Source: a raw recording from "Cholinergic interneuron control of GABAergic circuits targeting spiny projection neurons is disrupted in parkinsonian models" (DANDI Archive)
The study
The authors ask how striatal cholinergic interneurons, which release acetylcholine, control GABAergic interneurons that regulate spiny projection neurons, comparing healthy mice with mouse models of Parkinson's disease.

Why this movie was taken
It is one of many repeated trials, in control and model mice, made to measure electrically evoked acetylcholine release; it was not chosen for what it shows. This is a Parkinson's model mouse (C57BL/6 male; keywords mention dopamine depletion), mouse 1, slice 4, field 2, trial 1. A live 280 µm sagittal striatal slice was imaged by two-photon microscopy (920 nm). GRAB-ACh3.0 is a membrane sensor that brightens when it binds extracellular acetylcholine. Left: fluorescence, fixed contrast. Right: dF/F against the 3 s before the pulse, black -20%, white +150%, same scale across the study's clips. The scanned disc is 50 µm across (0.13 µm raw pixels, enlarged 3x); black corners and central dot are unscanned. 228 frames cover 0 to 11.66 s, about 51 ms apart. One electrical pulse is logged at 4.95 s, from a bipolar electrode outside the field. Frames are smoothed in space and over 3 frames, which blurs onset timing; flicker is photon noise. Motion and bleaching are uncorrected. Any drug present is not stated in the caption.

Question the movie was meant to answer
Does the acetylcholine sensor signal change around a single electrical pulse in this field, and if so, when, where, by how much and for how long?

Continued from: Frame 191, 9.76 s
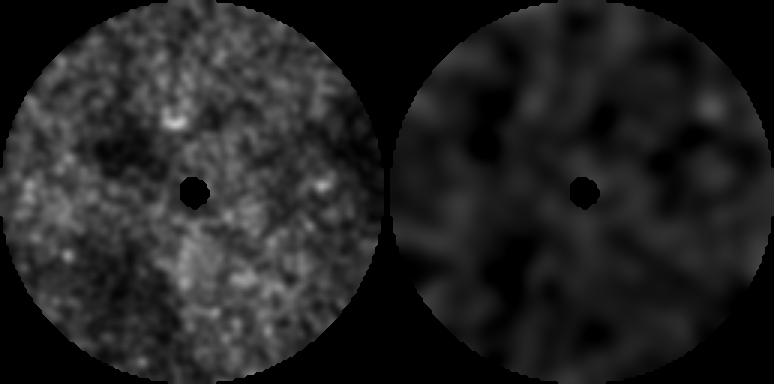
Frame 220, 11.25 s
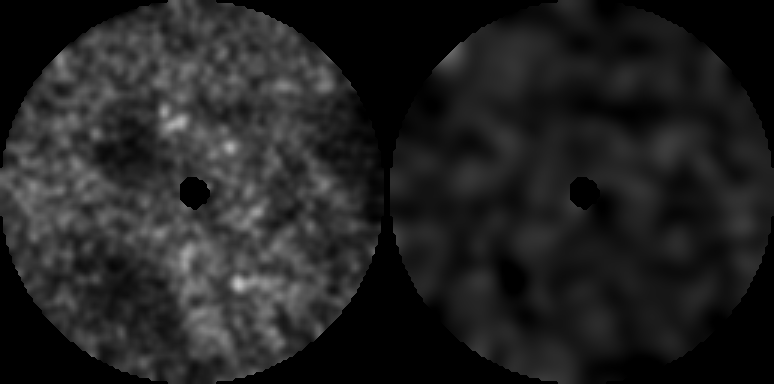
The striatal patch stays near its resting acetylcholine balance from 4.81 to 6.30 s after the logged pulse. The neuropil average is steady at about 3% below baseline, on the same slow decline as before, with no field-wide rise that would mark another synchronous release. The dips seen in the presumed soma and dim lower-left tissue at 9.76 s have largely gone by 10.02 s, and later dips lie elsewhere, so there is still no resolvable cholinergic pause.

A small raised spot at the presumed soma's lower border at 10.48 s rises and falls symmetrically over three frames, and a stronger one at the lower margin, about 40% at 10.79 s, is gone within about 0.1 s. Acetylcholine leaving the sensor should fade over several frames, as the evoked signal did, so these look like single-frame noise spread by smoothing. A very small local release cannot be excluded.

The presumed soma and its neighbouring bright cluster persist at similar brightness, so baseline and focus are largely preserved. Recovery therefore looks lasting, though one trial cannot show how dopamine depletion shaped the response.

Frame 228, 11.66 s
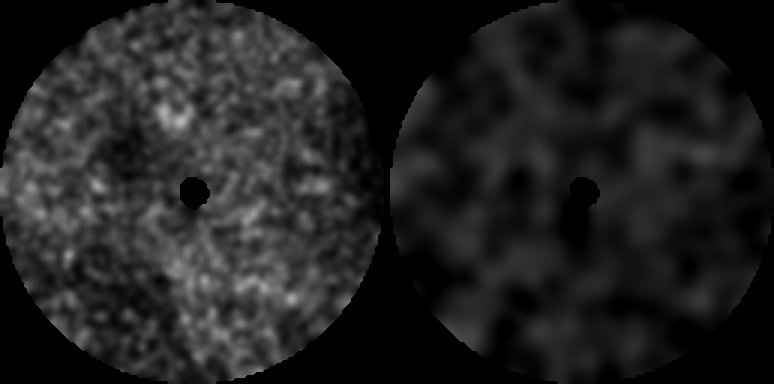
The striatal patch ends the trial near its resting acetylcholine balance, 6.30 to 6.71 s after the logged pulse, with no second synchronous release. Dips in the dim lower-left tissue at 11.25–11.30 s and beside it at 11.51 s each vanish within about 0.1 s, and a new one forms just below the centre by 11.61 s, so they look like noise rather than a cholinergic pause. The neuropil average ends 3–4% below baseline, probably slow bleaching. Flicker is coarser at 11.66 s, probably because smoothing has no later frame to average. The presumed soma and its bright cluster persist, so focus has held.

Across the trial, acetylcholine binding rose once, nearly field-wide, around the pulse. In the neuropil it peaked at about 70% dF/F within 0.1 s, halved by about 0.21 s and was near rest by 0.6 s, decaying with a time constant of about 0.16 s. That fits one brief, synchronous release from many cholinergic axons, followed by rapid clearance, probably by diffusion and acetylcholinesterase. Whether dopamine loss changed its size or duration needs control slices and repeated trials.

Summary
Striatal cholinergic axons release acetylcholine into the neuropil, where diffusion and acetylcholinesterase remove it. GRAB-ACh3.0 reports the transmitter that binds to sensor-bearing membrane. From 0 to 4.83 s, this patch stayed at its resting balance, with only shifting noise on a slow decline of a few percent. Binding then rose across most of the neuropil at 4.88–4.98 s. It averaged about 70% dF/F at 4.98–5.03 s, fell to a little over half of that by 5.14 s and to about 15% by 5.29 s, and was near rest by 5.55 s. The centre appeared to lead the edge, but other fields show the same order, which points to scan timing; no spread from one source is needed. The rise suggests that many varicosities released together, probably because the pulse excited their axons. The decline probably reflects diffusion, acetylcholinesterase and sensor unbinding. A presumed soma and the dim lower-left tissue responded weakly. From about 6 to 11.66 s, no second release appeared; the average slipped to 3–4% below baseline, as expected of slow bleaching. Dark and bright landmarks kept their places, so focus loss is unlikely to explain the recovery.

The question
Yes. The sensor signal rises once, around the 4.95 s pulse, across nearly the whole field except the presumed soma and dim lower-left tissue. The neuropil average peaks at about 70% dF/F (mostly 53–85%) at 4.98–5.03 s, or about 65% for the whole disc. It halves about 0.21 s after the pulse, decays with a time constant near 0.16 s and is near rest by 0.6 s. Smoothing flattens the top, so the underlying peak is probably nearer 80%. Onset is answered only partly: the small rise at 4.88 s fits smoothing of one abrupt jump in the frame spanning the pulse. Frames at 4.88–5.29 s show the response; 6.32–11.66 s show lasting recovery. One trial cannot reveal any effect of the disease model: two control fields peak at about 35% and 58%, while another field from this same mouse reaches about 137%.

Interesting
1. The signal halves within about 0.12 s of the end of the plateau. In five other fields it halves 0.19–0.37 s after the pulse, so the sensor itself can dim this fast, and the slower fields may hold acetylcholine longer. In other striatal slices, inhibiting acetylcholinesterase prolongs this sensor's signal (PMC13449880), whereas a model gives diffusion the main role close to release sites (PMC8878708). I am confident of the fast fall, but not of its cause. Faster unsmoothed scans, an acetylcholinesterase inhibitor and calibrated acetylcholine puffs would separate clearance from unbinding.

2. The dim lower-left tissue rises only about 10–15% even in dF/F, which should cancel sensor density, and the map's damping of dim areas does not account for this. Its baseline may be mostly background light, or less acetylcholine may reach it, for example within a fibre bundle. By contrast, the bright cluster beside the presumed soma responds as strongly as the neuropil, so it is mostly sensor, not autofluorescence. The weak response is fairly certain; its cause is not. Background subtraction, saturating acetylcholine, and staining for cholinergic axons and myelin would help.

3. No broad undershoot beyond the slow drift follows the response, although cholinergic interneurons often pause after synchronous activation. The pause may be weak here: it is lost in parkinsonian mice made dyskinetic by L-DOPA (PMC12187130), though this mouse's treatment is not stated. Resting tone may also bind too little sensor to reveal it, or the decaying signal may cover it. My confidence is low. Averaged trials, a muscarinic antagonist to find the sensor's unbound floor, and cell-attached recordings in control and depleted slices would test this.

